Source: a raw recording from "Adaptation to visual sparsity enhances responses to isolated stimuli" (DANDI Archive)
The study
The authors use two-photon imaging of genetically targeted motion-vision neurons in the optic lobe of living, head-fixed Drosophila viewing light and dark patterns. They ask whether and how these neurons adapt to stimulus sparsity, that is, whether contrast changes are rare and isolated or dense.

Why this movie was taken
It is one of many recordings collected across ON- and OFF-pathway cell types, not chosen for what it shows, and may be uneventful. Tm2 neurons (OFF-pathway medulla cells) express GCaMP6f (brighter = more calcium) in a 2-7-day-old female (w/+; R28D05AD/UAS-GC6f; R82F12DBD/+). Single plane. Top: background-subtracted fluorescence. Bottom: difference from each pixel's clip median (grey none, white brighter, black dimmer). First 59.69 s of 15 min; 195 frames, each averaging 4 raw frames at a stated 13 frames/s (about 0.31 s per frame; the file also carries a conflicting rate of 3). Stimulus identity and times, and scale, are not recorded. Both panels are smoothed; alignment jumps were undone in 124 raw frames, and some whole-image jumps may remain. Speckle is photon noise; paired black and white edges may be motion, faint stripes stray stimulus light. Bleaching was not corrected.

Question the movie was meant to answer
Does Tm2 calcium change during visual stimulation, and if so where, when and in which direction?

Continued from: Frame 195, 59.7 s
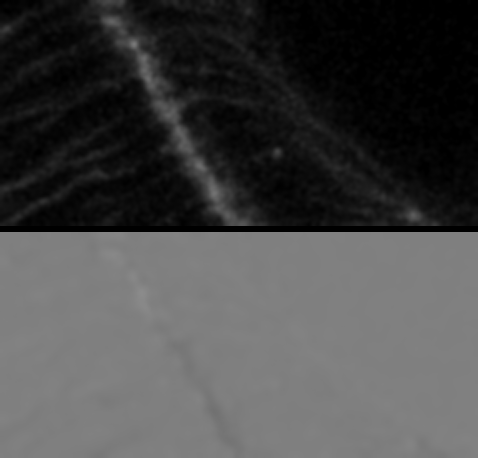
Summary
Tm2 neurons are columnar OFF cells. From other work, dimming excites them through L2 (PMC4496578), and their depolarisation lets calcium in, which GCaMP6f reports. Here the dense layer of arbors or terminals rests at low calcium (0.0, 14.8, 59.7 s) and rises in brief transients, with several connected fibres. A first response at 0.6–0.9 s fades slowly over about three seconds. Then seven transients recur about every 2.0 s, with most columns rising nearly in unison (5.2, 7.1, 9.2, 11.4, 13.2, 15.4, 17.2 s). After a quiet spell to about 27 s, responses become sequential. Calcium passes from upper to lower columns at 28.0–29.8 s, from lower to upper at 38.8–40.3 and 47.1–48.3 s, then from upper to lower again at 56.3–57.8 s. Weaker second responses follow two to three seconds after the first three sweeps, at 30.2–31.1 s (strong in the lowest columns), 41.2–41.8 s (middle, then upper) and 49.8–51.1 s (mainly lower). Apart from the first response, transients mostly clear within one to two seconds. Dark edges crossing neighbouring receptive fields probably explain the sequences, and full-field flicker the two-second series.

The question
Yes for calcium, and very probably yes for vision. The clear changes are increases, strongest in the dense layer, accompanying many incoming fibres and reaching far-side processes in some events. The ordered rise at 28.0, 38.8, 47.1 and 56.3 s is the firmest evidence within the movie, because the order survives when image displacement is allowed for. Of the frames above, 28.6 s shows a strong response and 46.8 s a local onset, against rest at 14.8 and 59.7 s. Recordings from other flies supply the missing control. Tm1 cells pulse on nearly the same two-second beat, and Mi1 cells, which prefer brightening, pulse with a similar period at other phases. The Tm1 cells and one of two Mi1 recordings then sweep one way at about 27 s, the other way at about 39 and 46 s, and the first way again at about 56 s. A shared visual schedule explains this far better than movement of one fly. Slight dips below the median do not establish inhibition. The seven pulses show no steady decline, but clipped brightness, unreadable upper columns and unknown stimulus content mean that adaptation to sparsity cannot be tested.

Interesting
First, the same columns are recruited in both orders. The rise crosses the readable layer in about 0.4 s in one direction and 0.7–1.0 s in the other. This could mean that Tm2 relays edge position without direction preference, as expected for a T5 input. I am confident of the orders; the difference in pace could come from the stimulus or the limited sampling. Mapping receptive fields and showing edges in both directions would test it.

Second, the fibres lead the neighbouring layer in upper-to-lower sweeps (28.3, 56.6 s) but outlast it in reversed ones (39.7–40.0, 48.0 s). They visibly climb toward the layer, and their time courses match layer points farther up better than those beside them, so they probably belong to those columns. Confidence is fairly high; sparse labelling or volume imaging could trace each fibre to its column.

Third, blank realignment edges accompany many strong responses (7.1, 17.2, 28.6, 56.9 s) and seldom the quiet spells, and the picture is displaced in the same direction when the upper columns are brightest (28.0, 40.0, 47.7 s). With the alignment jumps undone, the tissue lies close to its usual place. The bright response probably misled the image alignment, therefore, more than the brain moved, though some real movement is not excluded. Aligning to a calcium-insensitive marker would settle this and give more trustworthy amplitudes.

